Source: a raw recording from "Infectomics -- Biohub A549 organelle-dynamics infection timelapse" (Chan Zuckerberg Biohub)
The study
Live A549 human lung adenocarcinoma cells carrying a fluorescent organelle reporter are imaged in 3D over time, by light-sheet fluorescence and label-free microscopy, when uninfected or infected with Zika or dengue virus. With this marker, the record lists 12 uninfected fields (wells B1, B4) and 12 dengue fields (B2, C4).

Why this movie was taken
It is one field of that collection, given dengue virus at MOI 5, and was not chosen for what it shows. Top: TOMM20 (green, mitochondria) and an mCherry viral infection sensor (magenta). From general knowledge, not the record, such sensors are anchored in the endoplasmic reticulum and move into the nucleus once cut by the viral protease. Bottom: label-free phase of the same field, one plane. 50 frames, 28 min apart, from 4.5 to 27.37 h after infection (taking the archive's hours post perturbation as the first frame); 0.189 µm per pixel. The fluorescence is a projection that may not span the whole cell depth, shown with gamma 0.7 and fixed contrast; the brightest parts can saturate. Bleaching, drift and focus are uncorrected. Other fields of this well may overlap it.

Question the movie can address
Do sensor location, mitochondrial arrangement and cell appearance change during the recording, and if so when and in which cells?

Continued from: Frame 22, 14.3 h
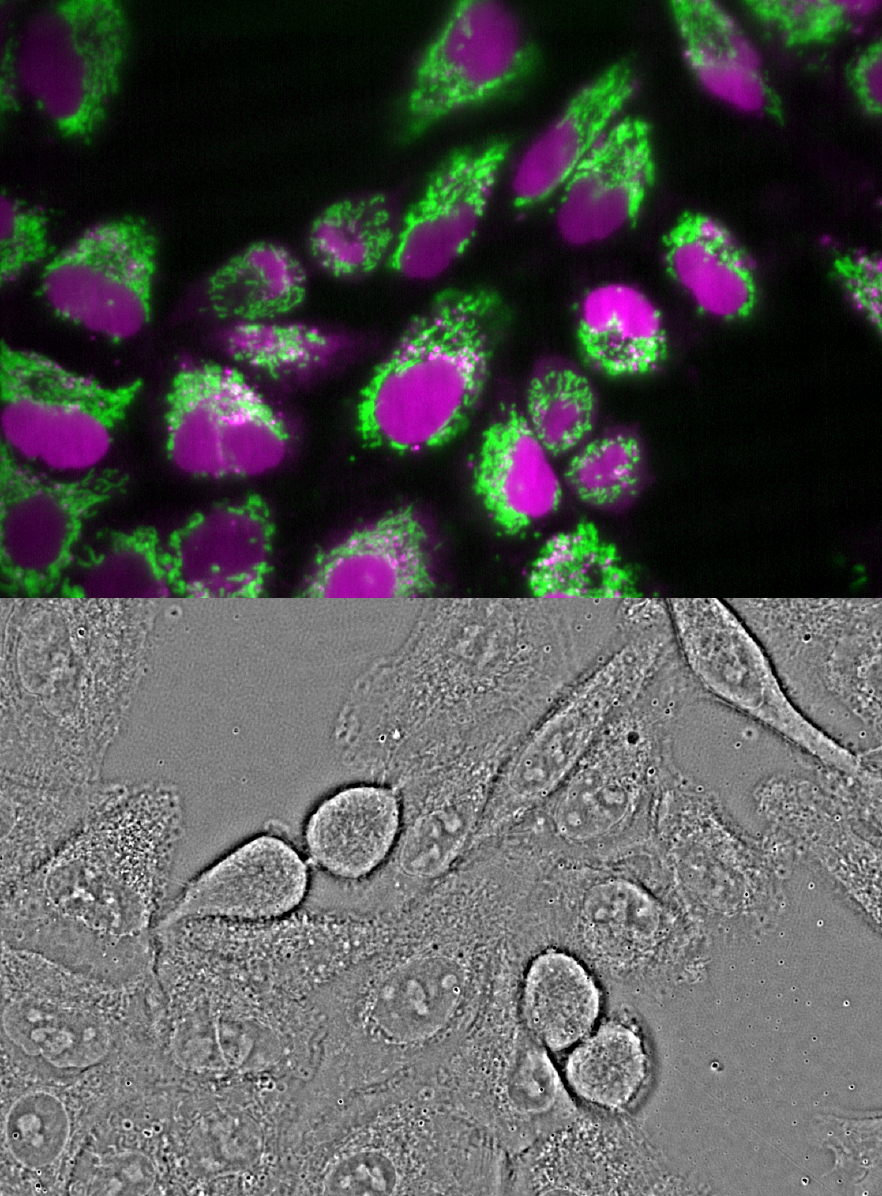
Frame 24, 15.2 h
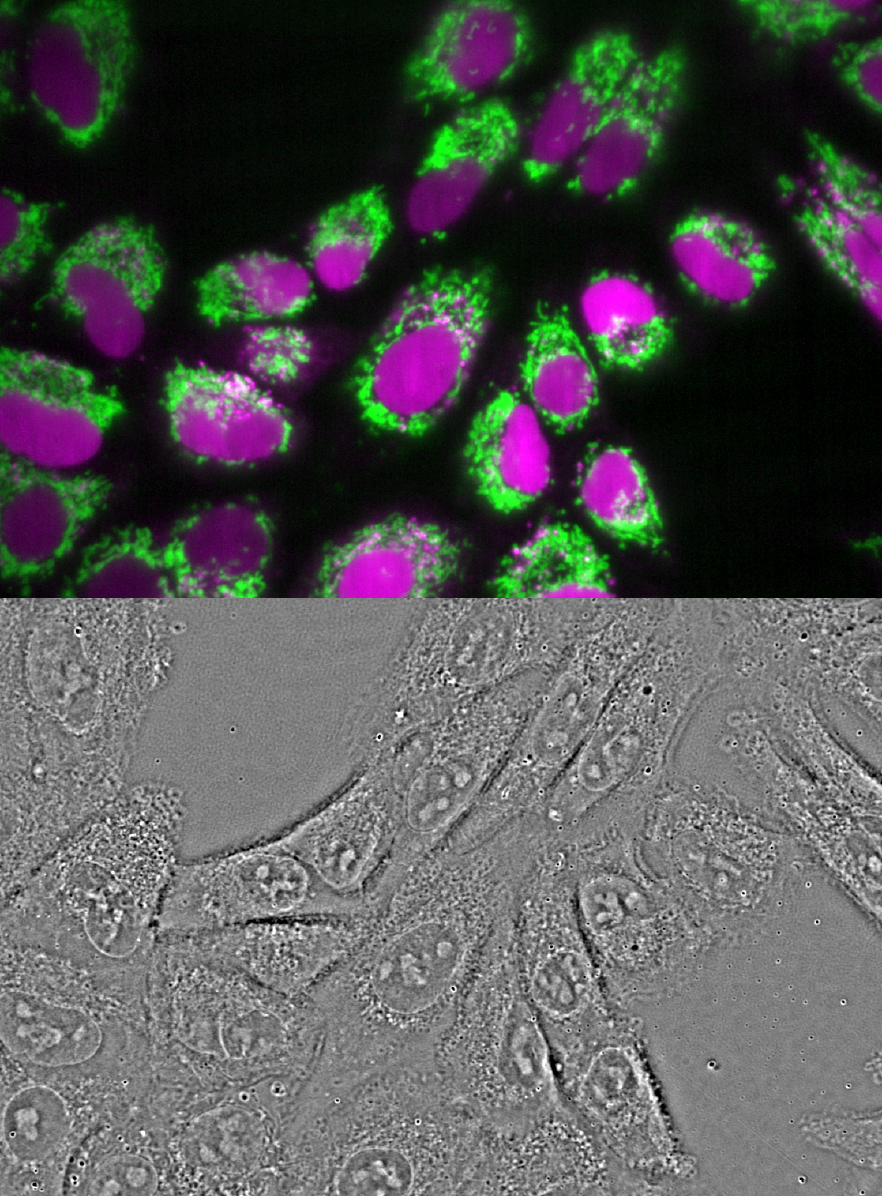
The paired daughters from both late divisions rapidly restore interphase nuclei and pull mCherry back into them. By 14.8 h all four cells have flattened from thick, rounded bodies, and mCherry fills their nuclei; by 15.2 h the nuclei are fuller and have nucleoli. Recovery at both sites within about one frame supports dilution at mitosis followed by nuclear import of an already released pool, rather than fresh cleavage in each daughter. It also strengthens the idea that daughters inherit their mother's sensor state, though this does not by itself show that dengue made the cut.

Mitochondria regather as the cells spread: separated pieces become denser perinuclear networks, with one-sided caps in several daughters. This is normal post-mitotic rebuilding.

The earlier edge cell's inner daughter keeps one of the brightest nuclei, while lower-left nuclei stay dim, so the response remains uneven. Bright cells are still well spread, without obvious blebbing or detachment. The spindle-shaped cell near the upper right, which had been drawing toward the upper border, is gone by 14.8 h; whether it left the field there cannot be seen.

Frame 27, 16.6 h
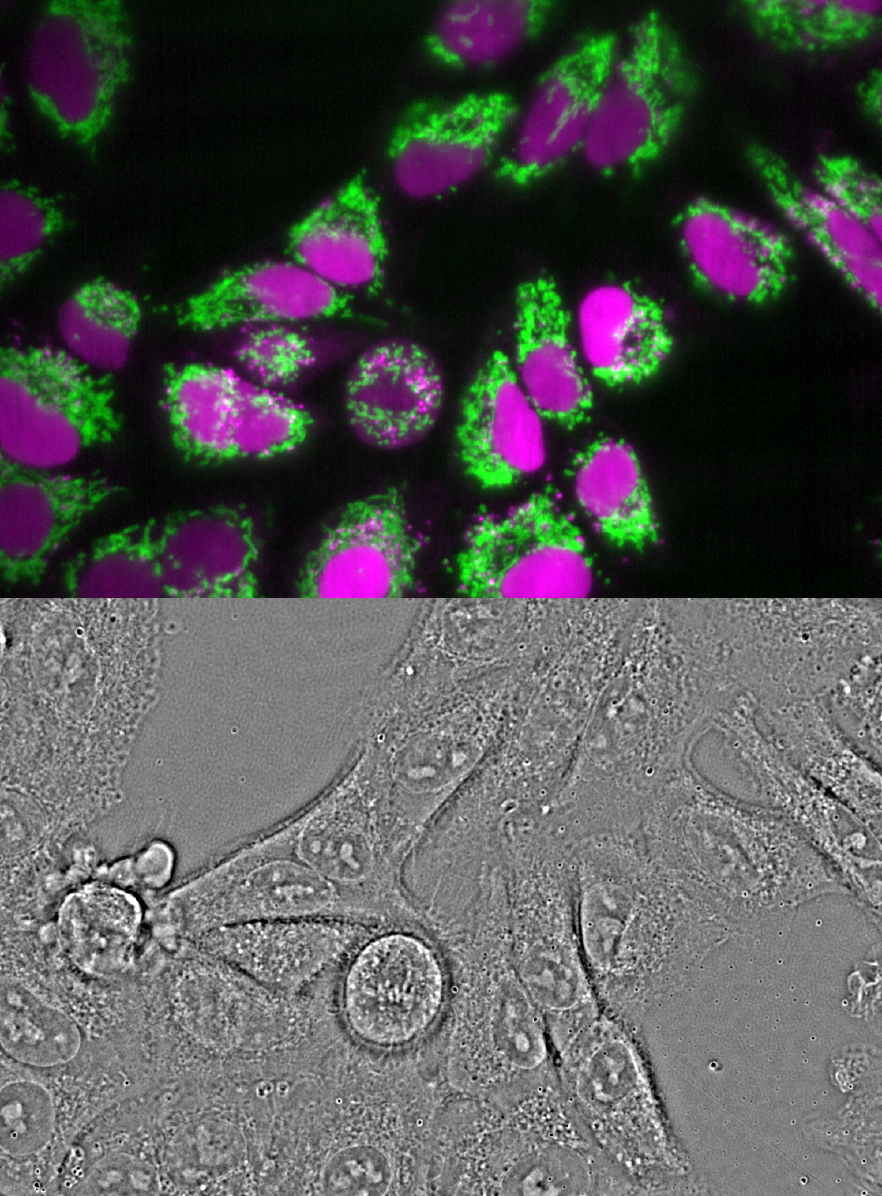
A cell at the left edge of the sheet probably begins to die, while another with an mCherry-filled nucleus enters mitosis. Between 16.2 and 16.6 h the left cell abruptly contracts and throws out large blebs, and its mitochondria collapse into a tight cap. mCherry stays in a compact nuclear region instead of dispersing as it did in dividing cells, so apoptosis-like contraction is more likely than mitosis, though later frames must show whether the cell recovers. Its nuclear signal had been moderate, not among the brightest, so this death cannot be tied to strong sensor release. Dengue is a plausible cause, since two uninfected fields show no such death, but one cell cannot establish it.

The large cell in the middle of the sheet, earlier described as below the centre and one of the first to fill its nucleus, is still spread at 16.2 h, then rounds by 16.6 h with chromosomes probably aligned in a central plate. Its nuclear mCherry disperses, and short mitochondria surround the chromosome region. This again supports dilution after envelope breakdown, and shows that an early responder can still enter mitosis. The brightest nuclei remain in spread cells with dense, threaded networks, so strong sensor signal still does not predict collapse.

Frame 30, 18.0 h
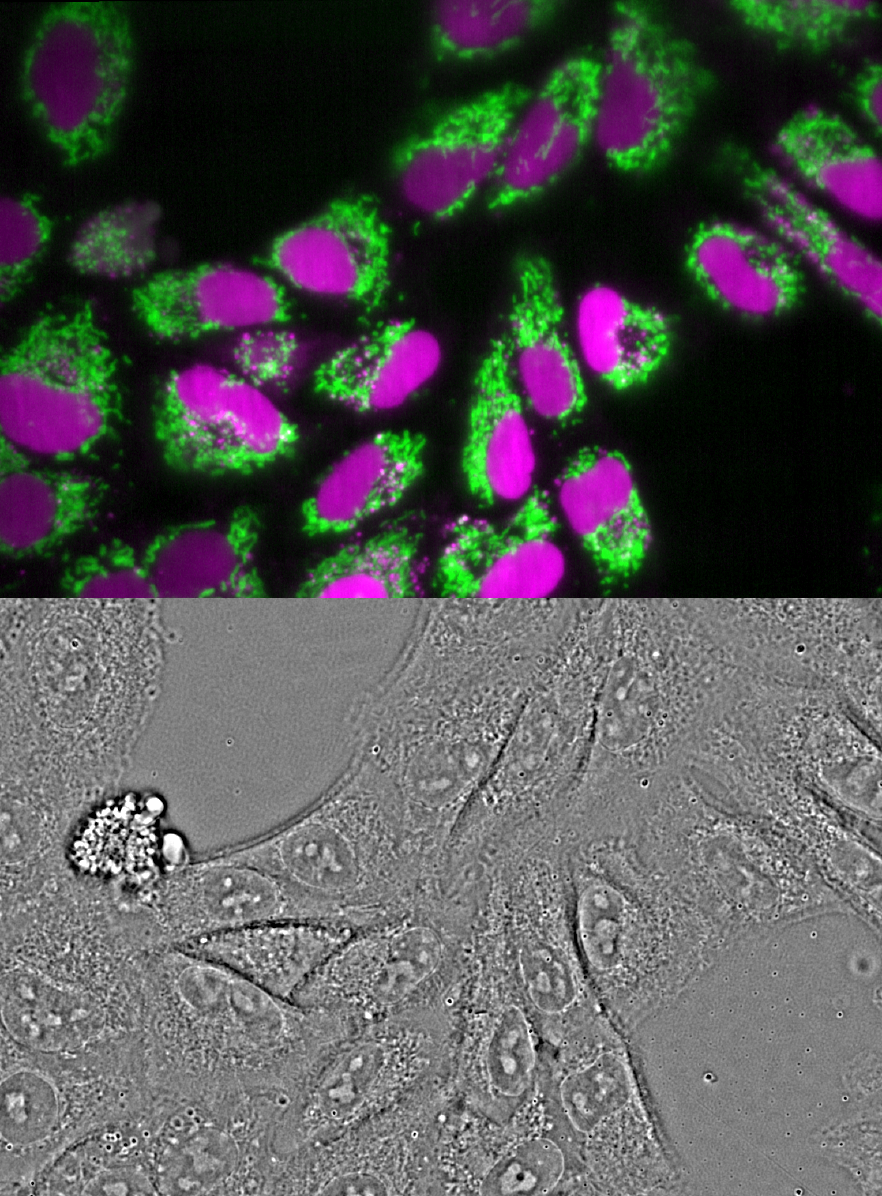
The cell at the left edge completes its death, while the large mid-sheet cell finishes dividing. By 17.1 h the dying cell has shrunk into a granular, beaded remnant and its compact nuclear mCherry is gone; it does not recover by 18.0 h. Soluble mCherry probably leaked out through a failing plasma membrane, as in late apoptosis or secondary necrosis, while membrane-anchored TOMM20 persists dimly. The cause remains unknown, and its neighbours stay spread.

The mitotic cell has split into two daughters by 17.1 h, with mCherry already concentrated in both nuclei. By 18.0 h they have flattened, their nuclei have filled out and regained nucleoli, and their mitochondria have regathered beside the nucleus. This again fits re-import of an inherited free pool.

In the binucleate cell, mitochondria and mCherry puncta shift off much of the paired nuclei, so their apparent brightening may partly be uncovering. Both nuclei brighten together, as expected if they import from one shared cytoplasm. Other bright-nucleus cells keep threaded mitochondria, and the nuclei at the lower left remain comparatively dim.

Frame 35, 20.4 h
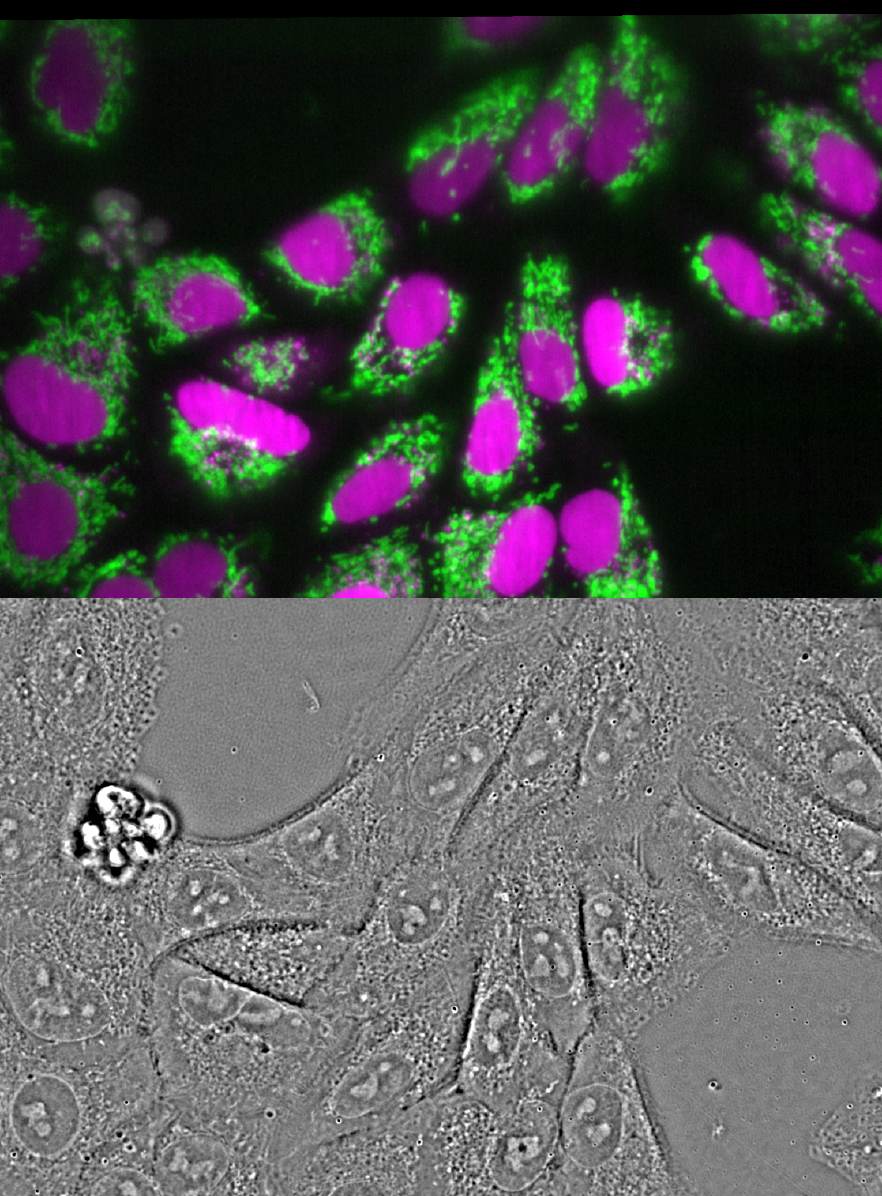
The sheet enters a quiet stretch: no cell rounds for mitosis and no further death begins, while mCherry stays nuclear in most cells. Outside the nuclei, bright cells now show mainly puncta in place of the early reticular haze and nuclear rims, as expected if cleavage has drained the ER-anchored pool. Strong nuclear signal still coexists with spread cytoplasm, intact nucleoli and dense, often threaded mitochondria. The lower-left and upper cells remain dimmer, so sensor state is still uneven. Two hours without mitosis in so few cells need not mean viral arrest.

The binucleate cell's two nuclei are now almost fully uncovered as mitochondria and mCherry puncta gather along one side, and phase shows them side by side with their own nucleoli. Its triangular neighbour, the other product of the division at 8.2 h, holds mitochondria, puncta and faint diffuse mCherry but no nucleus. It is almost certainly an enucleate cell: with no nucleus to import free mCherry, the released pool stays in the cytoplasm.

The dead cell's granular remnant coarsens into large, round bodies by 19.9 h, with TOMM20 puncta giving way to weak, diffuse signal. This is probably membrane swelling and breakdown after death.

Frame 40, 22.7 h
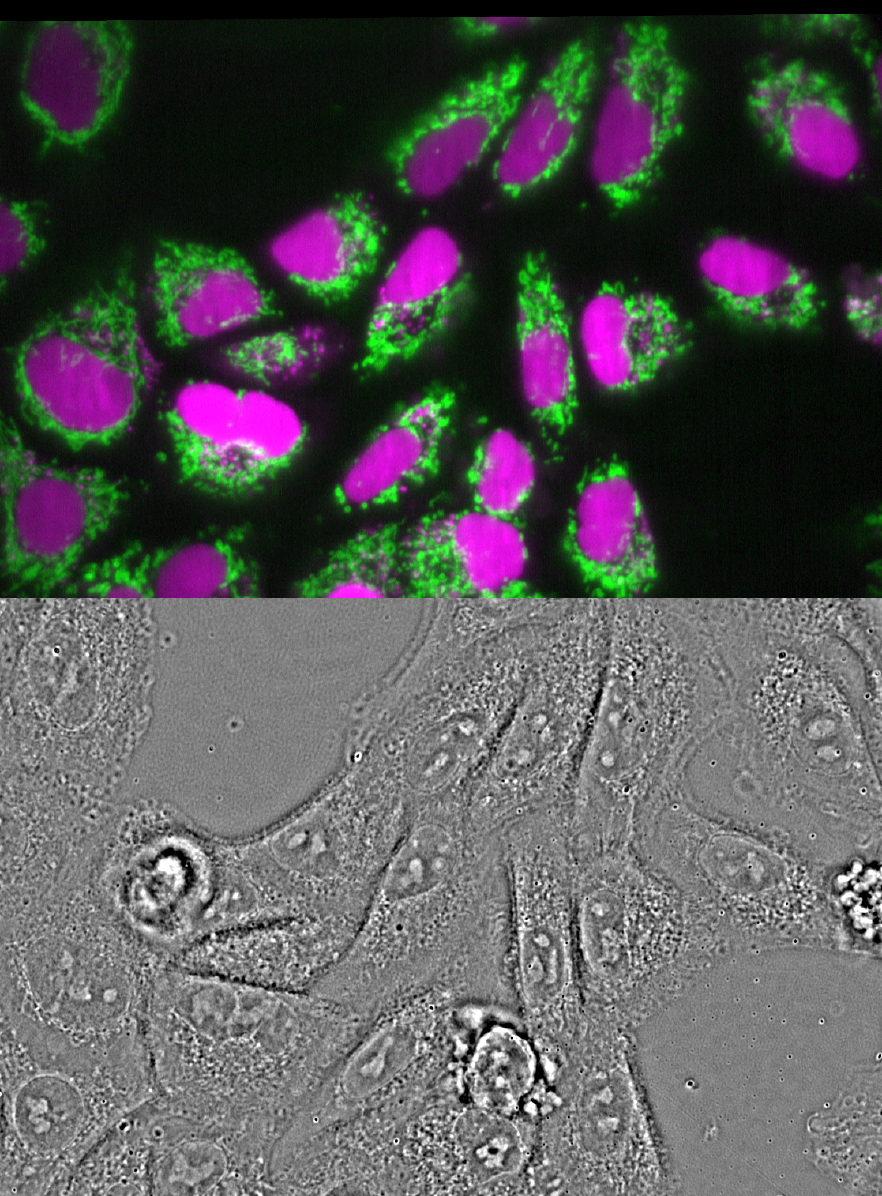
Death resumes in the sheet and now reaches a cell with strong nuclear mCherry. The spindle-shaped cell below the centre is well spread until 22.2 h, then by 22.7 h it has contracted and is surrounded by blebs, its mitochondria pulled into a thin shell around the nucleus. mCherry stays in a shrunken nucleus whose outline and internal bodies remain visible in phase, so this is probably apoptotic contraction rather than mitotic rounding. A shrunken, blebbed body also appears at the right border, perhaps the cell that was leaving there. Late viral cytotoxicity is the likelier cause, because two uninfected fields show no deaths while other dengue-treated fields lose several cells around this time. Even so, equally bright neighbours stay spread with threaded mitochondria, so sensor signal alone does not predict which cell dies.

The earlier corpse loses its last fluorescence and merges into one ringed, rounded body against its neighbour, through further swelling or possibly engulfment. The binucleate cell's paired nuclei separate more clearly and become the brightest in the sheet, consistent with continued mCherry import, though cell shape may contribute. No cell divides.

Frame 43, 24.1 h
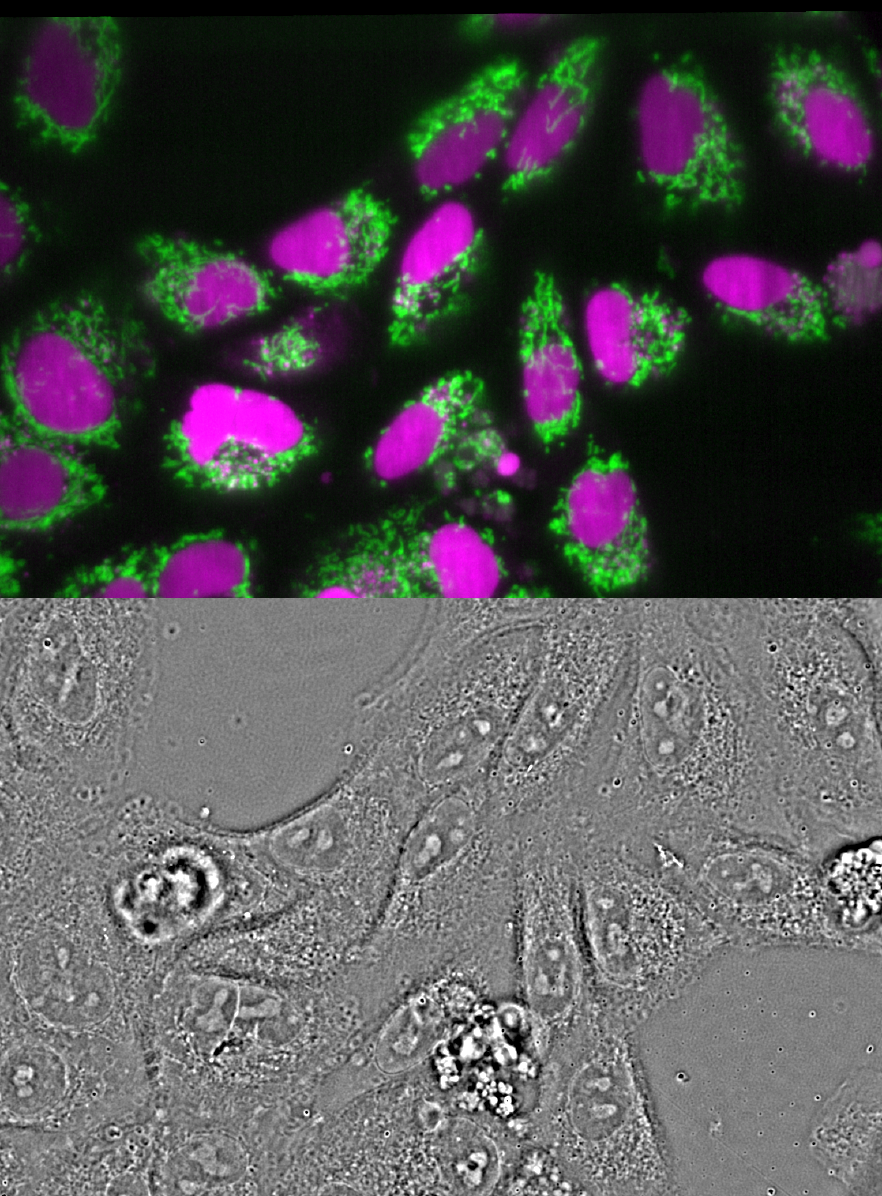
The spindle-shaped cell completes its death, as a cell with strong nuclear mCherry breaks into a cluster of rounded bodies. By 23.2 h, within one frame, its intact nucleus and most of its mCherry are gone. This supports the apoptotic reading over mitosis: free mCherry probably spread into the blebs and leaked out, while membrane-anchored TOMM20 stays in clumps. By 24.1 h TOMM20 outlines hollow rings, perhaps swollen mitochondria or membranes around vesicles, and one small body is rich in mCherry, probably a still-sealed apoptotic body or nuclear fragment. The cluster now lies against its neighbour, which remains spread; engulfment cannot be judged.

Survivors with equally bright nuclei keep mitochondrial networks, and upper cells show long threads, so strong sensor signal still does not predict death. One upper cell pulls away from its pair and broadens as thin cytoplasm closes the nearby gap, so motility persists. The enucleate-looking cell draws its mitochondria into a tighter cluster while its faint mCherry stays diffuse, consistent with lacking a nucleus. No cell divides.

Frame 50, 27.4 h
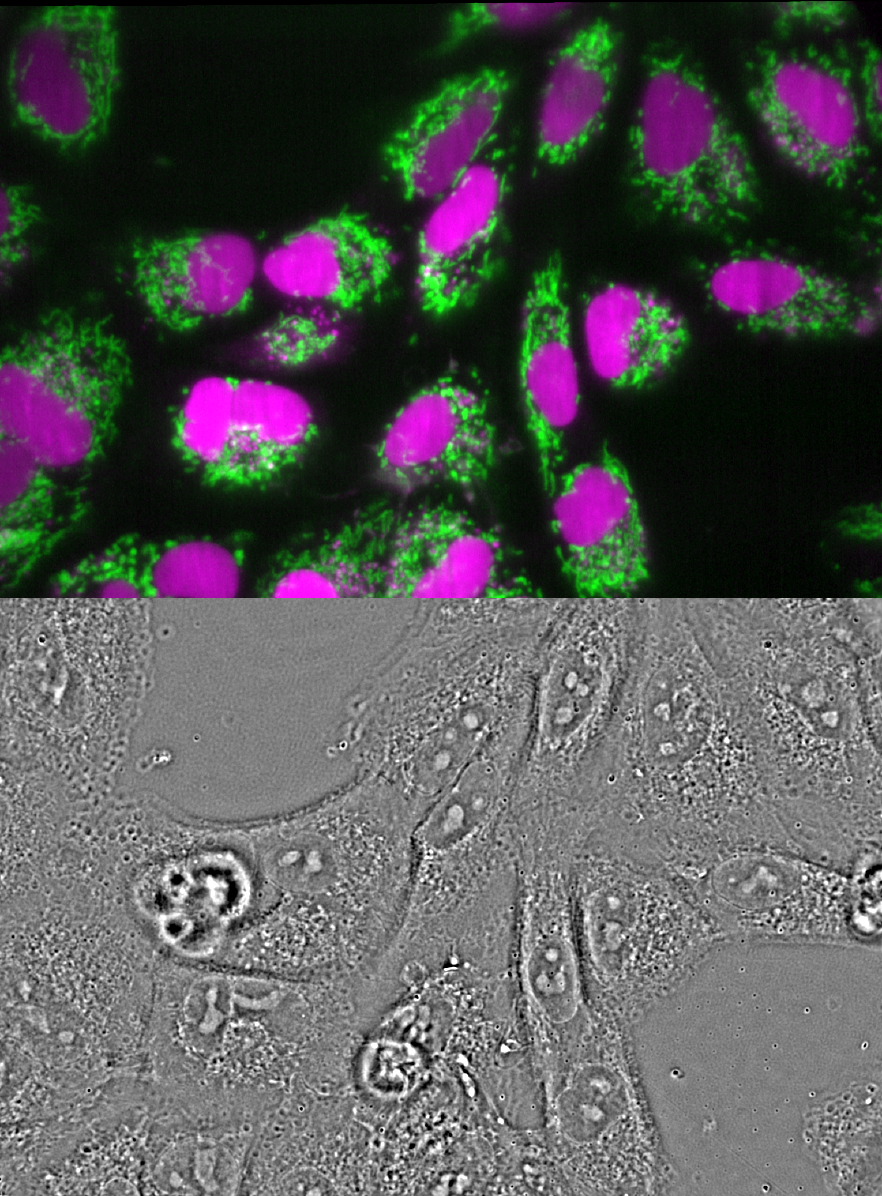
The sheet ends the recording by clearing or dispersing its latest corpse, while survivors keep nuclear mCherry and stay motile. By 24.6 h the corpse has lost its mCherry-rich body, and over the next two hours its TOMM20 rings fade, probably through leakage and breakdown of the remnants. By 25.0 h much of its blebbed cluster has condensed into one ringed body, which stays beside the neighbour's nucleus while loose fragments scatter. As with the first corpse, this could be engulfment, which epithelial cells can perform, but adhesion alone would look similar.

The upper pair separates further as the cell below moves up, and one mid-sheet cell stretches with its mitochondria aligned lengthwise. No death begins and no cell divides. About ten hours have passed since the last split. Two uninfected fields keep dividing over this time, so viral slowing is plausible, but many cells here are recent daughters and a bright-nucleus cell elsewhere in this well divided at about 20 h.

Overall, sensor release rises unevenly from about 8–9 h, and nuclear mCherry ends about seven times brighter than in uninfected fields, where it stays near its starting level. That ties the release to dengue exposure. Mitochondrial collapse is confined to dying cells, and by eye survivors' networks look no more fragmented than uninfected ones.

